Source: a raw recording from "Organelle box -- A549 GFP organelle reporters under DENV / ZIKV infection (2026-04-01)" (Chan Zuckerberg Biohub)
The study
Live A549 human lung adenocarcinoma cells, each well carrying one GFP-tagged organelle marker (SEC61B, TOMM20, EEA1 or CLTA), were imaged in 3D every 6 h on a spinning-disk confocal, either uninfected or with Dengue or Zika virus.

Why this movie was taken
It is one of 6 uninfected control fields (well B2) with the TOMM20 marker, collected for comparison with 17 Dengue and 16 Zika fields; it was not chosen for what it shows. Two grey panels show the same field. Left: GFP-tagged TOMM20, marking the mitochondrial outer membrane, as a maximum projection that may not span the cells' whole depth, reduced in size, gamma 0.7; the brightest parts can saturate. Right: label-free phase reconstructed from brightfield, one plane. Scale 0.352 µm per pixel; no scale bar or clock is printed. There are only 4 frames, at 0, 6, 12 and 18 h after the first, so cells can move, divide or detach unseen between them. No virus was added to this well. Contrast is fixed; bleaching, drift and focus are not corrected. Fields of one well may overlap and are not independent replicates.

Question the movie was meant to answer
What do the mitochondrial marker's distribution and the cells' shape, number and arrangement look like over 18 h without virus, and do they change?

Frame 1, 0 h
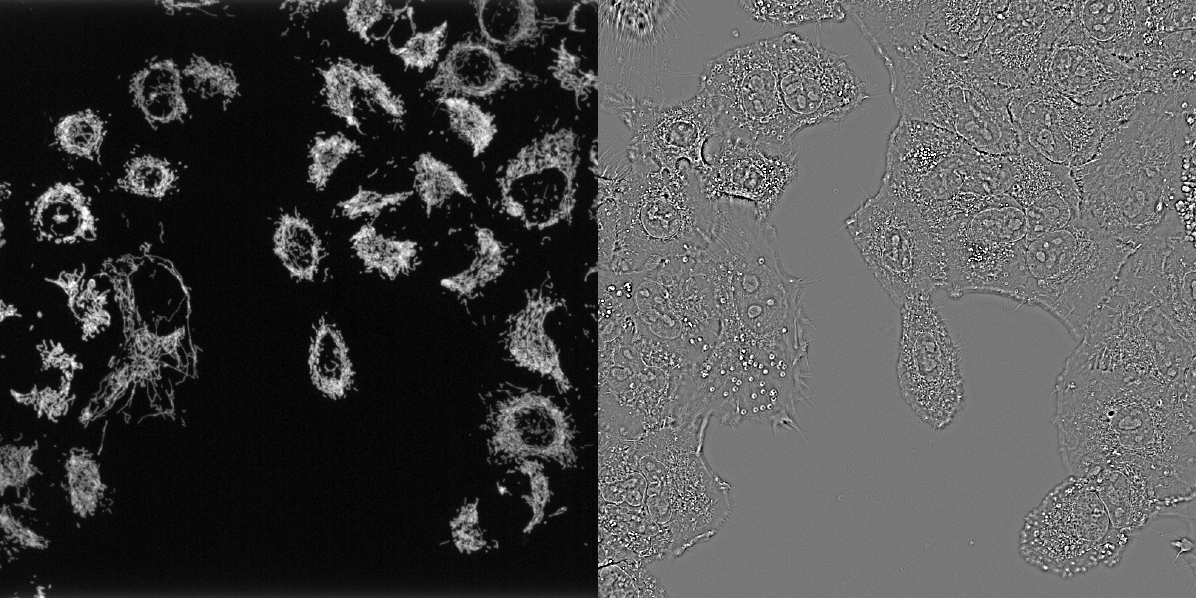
These A549 cells, a lung adenocarcinoma line, grow as epithelial islands while their mitochondria are continually remodelled. TOMM20, a receptor of the outer-membrane protein import complex, outlines these organelles. From other work, mitofusins and OPA1 fuse them, DRP1 divides them, and kinesin and dynein move them along microtubules. Flaviviruses can disturb this balance; Zika, for example, fragments mitochondria in neural cells (PMC7785723). This virus-free field shows how much mitochondria and cells vary on their own.

At the start most cells look attached and well spread, joined in two main islands with open substrate over about 30% of the field. Phase shows nuclei with distinct nucleoli, and thin lamellae at the free edges where cells could advance. Most cells hold a dense network of short to medium tubules around or to one side of the nucleus, with only scattered mitochondria further out. The lamellae therefore extend well beyond the TOMM20 signal, and dark gaps in it are often cytoplasm rather than empty substrate.

One cell, in the upper left corner, has rounded up and stands on a fan of radiating retraction fibres. It is probably in mitosis, although cells losing adhesion also round up and leave such fibres (PMC10165398). Its mitochondria are missing from the projection, probably because it rises above the imaged depth.

The cells already differ. One large, spread cell in the left island has long, thin, sparse filaments and many round droplets or vacuoles, while its neighbours carry thicker, clumped mitochondria. Stress, cell-cycle stage or tag expression could each explain this, but infection is not expected here.

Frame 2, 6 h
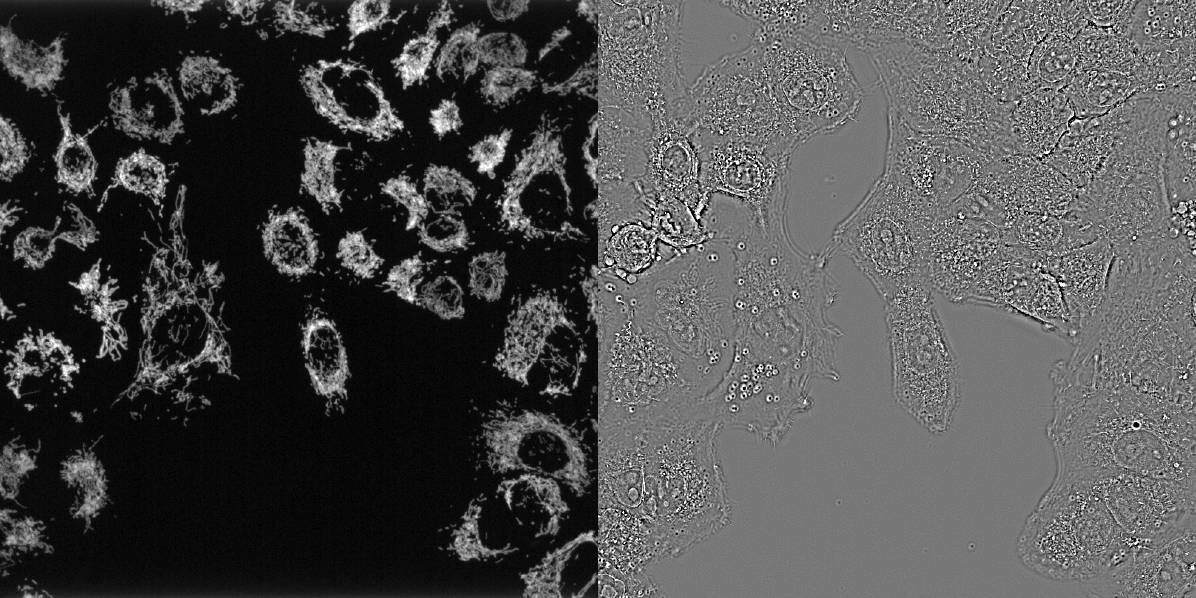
The islands are growing denser and closing the open substrate between them, which falls from about 30% to 24% of the field. Separate mitochondrial networks rise from roughly 36 to 50 in a hand tally that includes cells at the border. In the right island several are small, compact and in adjacent pairs. Division is the likeliest source, since daughters inherit about half the mother's mitochondria, but cells moving in could contribute. In the upper right, one network has given way to two compact ones that together carry about as much TOMM20 signal, as partition would predict. In the left island, two neighbouring cells with refractile borders sit where one ring-like network lay before. They may be recent daughters still respreading.

The corner where a rounded cell stood is now covered by spread cells with visible mitochondria. They could be its daughters, but neighbours could also have moved in.

Spreading cells now bridge the islands along the top. The large vacuolated cell has advanced its edge by about 10 µm, and its lamella meets a corner of the right island. These two contacts enclose a pocket of open substrate, which fits protrusion and migration into free space.

Mitochondria stay tubular and mostly perinuclear, following their cells as they change shape, with no general fragmentation or collapse. The large vacuolated cell has rearranged its long filaments and kept its droplets, so its state persists without virus.

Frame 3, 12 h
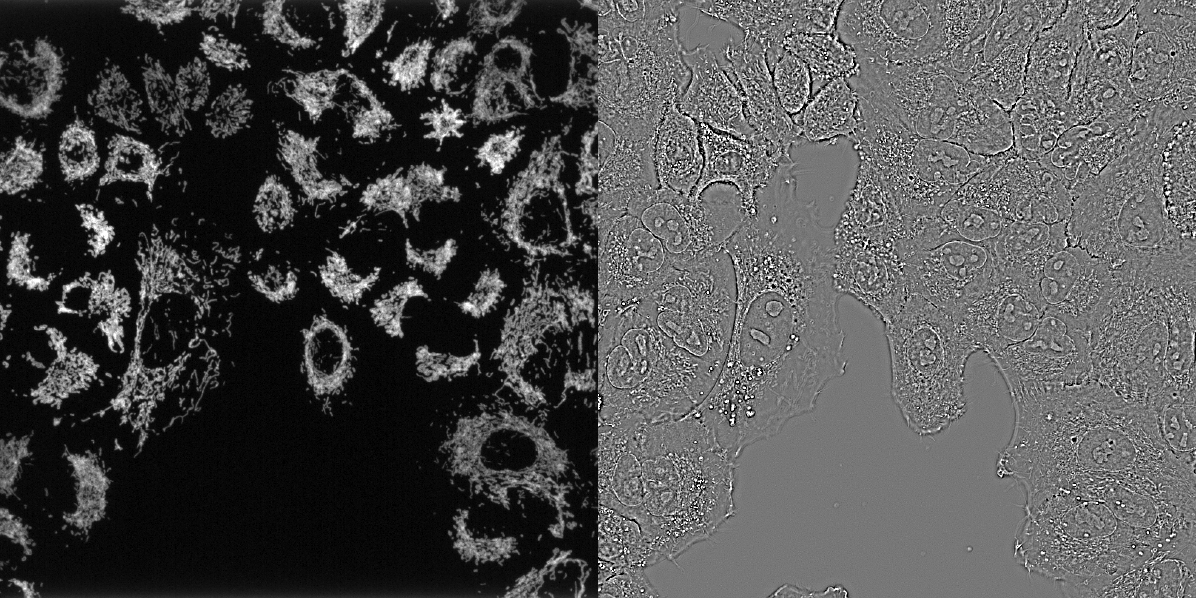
The cells keep spreading and probably multiplying, and open substrate falls to about 17% of the field. In the left island's upper part, two broad cells with ring-like networks at 6 h have given way to four compact cells with refractile borders, each holding a smaller, dim TOMM20 network. Both probably divided and shared out their mitochondria, though mitosis again fell between frames. Part of the dimness may arise because compact, taller cells extend beyond the projected depth. The open patch above them is shrinking, as neighbours continue to spread over what was bare substrate from the start.

The presumed daughters from 6 h have flattened: the left island's refractile pair has lost its bright borders, and the right island's crowded networks have moved apart. This strengthens the division reading. Several of those networks now form a crescent on one side of the nucleus, probably as microtubule-based transport repositions mitochondria in respreading cells. They remain tubular, so perinuclear clustering alone would not indicate infection.

The large vacuolated cell has widened its contact with the right island, so the pocket of substrate enclosed at 6 h has shrunk from about 980 to 340 µm². Its free edge below has barely advanced. Its droplets now cluster at both ends of the nucleus, and its mitochondria have partly changed from long filaments to short separate pieces, most clearly out in the lamella. This suggests that fission has outpaced fusion there, while the other cells show no such shift. The lower right cells also advance, narrowing the bay beside the elongated edge cell.

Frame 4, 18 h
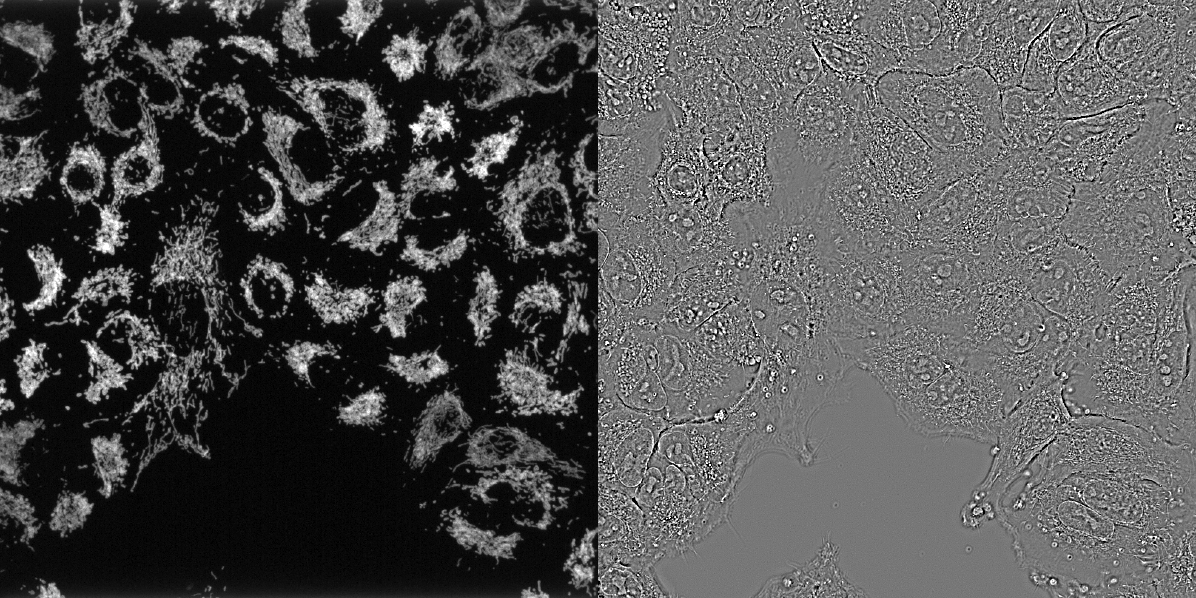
The two islands complete the merging begun by earlier contacts: the pocket between them has closed, and open substrate, now about 12% of the field, lies mainly below. The large vacuolated cell and right-island cells now meet along most of the former channel. The large cell has drawn out along its axis, with filaments packed at both ends of the nucleus and droplets dispersed again. Its mitochondria are a mixture of short pieces and some longer filaments, so its polarity and organelle layout stay dynamic.

Division probably still adds cells. The elongated edge cell's single ring network has given way to two small networks inside a broader advancing front. At lower right, two similarly dim networks lie where one large ring was; one belongs to a spindle-shaped cell whose thin, blebbed process may be a retracting tail. Migration could contribute to both changes.

The four compact upper-left cells have flattened. At least three can be matched to rings or crescents of mitochondria that frame their nuclei, and these are brighter than at 12 h, as expected if spreading brings the whole network back into the imaged depth. This supports recent division.

Across 18 h, uninfected cells grow denser and rearrange while most mitochondria remain tubular and perinuclear. Differences in clustering, length and brightness therefore arise without virus, and only shifts beyond this range would suggest infection.

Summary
A549 islands fill free substrate by dividing and by extending lamellae, while each cell remodels and redistributes its mitochondria. From other work, fusion, fission and microtubule motors maintain this network; the movie shows only their net outcome, through TOMM20.

At 0 h, two main islands flanked an open channel, most cells held tubular, perinuclear mitochondria, and one cell at the upper left corner had rounded up on retraction fibres, probably in mitosis. By 6 h, spread cells covered that corner, the right island contained more and smaller networks, some paired, and the islands touched along the top and through the lamella of the large vacuolated cell, enclosing a pocket of substrate. By 12 h, the pocket had shrunk, two broad upper-left cells had been replaced by four compact ones with small, dim networks, and presumed daughters from 6 h had flattened. By 18 h, those four had flattened too, at least three with rings or crescents of mitochondria around their nuclei, and the pocket had closed. Division probably explains much of the gain in cells, but no division was followed from mother to daughters, and migration could contribute.

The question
The movie answers partly. All four frames show mostly tubular, perinuclear mitochondria, without general fragmentation or collapse. Their arrangement changes within cells, between rings, crescents and compact clusters. Open substrate falls steadily from about 30% to 24, 17 and 12% of the field, and separate networks rise from roughly 36 to nearly 60 by hand tally, border cells included. Cells alternate between compact and spread shapes (clearest at 6, 12 and 18 h). Mean TOMM20 brightness within mitochondria stays nearly level, so bleaching is not obvious.

Six-hour gaps hide mitoses, cell tracks, deaths and mitochondrial dynamics. A projection that may miss part of the cell depth makes the brightness and size of individual networks unreliable, especially in rounded or compact cells. Two other fields of this well also fill their open substrate over 18 h, but they are not independent replicates, and controls from separate wells are needed before comparison with Dengue or Zika.

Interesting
1. The large vacuolated cell keeps sparse mitochondria and round droplets at every time point, yet remains motile: its edge advanced about 10 µm by 6 h, then slowed as it met the other island. Its long filaments partly gave way to short pieces, most by 12 h, while the rest of the field did not change in this way. It could be senescent, polyploid or metabolically stressed. I am confident of the phenotype, less so of the shortening in a single projection, and not of the cause. Neutral-lipid and lysosome dyes, DNA content, senescence markers and faster imaging of fission and fusion would separate these.

2. Two compact, bright networks in the upper right island replace one larger network by 6 h and apparently persist to 18 h, while other presumed daughters spread. At 6 h the pair together carries about as much TOMM20 signal as the earlier network, as expected for sisters. They may be confined by crowding or share inherited tag expression. Identity is moderately likely, cause uncertain. Lineage tracking with a nuclear marker, at controlled density, would test this.

3. Mitochondria form one-sided crescents at every time point, and commonly at 12 and 18 h, even in cells inside the island. These might reflect centrosome position or polarity. The pattern is clear, the mechanism a guess. Co-imaging centrosomes and microtubules, then inhibiting dynein or depolymerising microtubules, would test it.

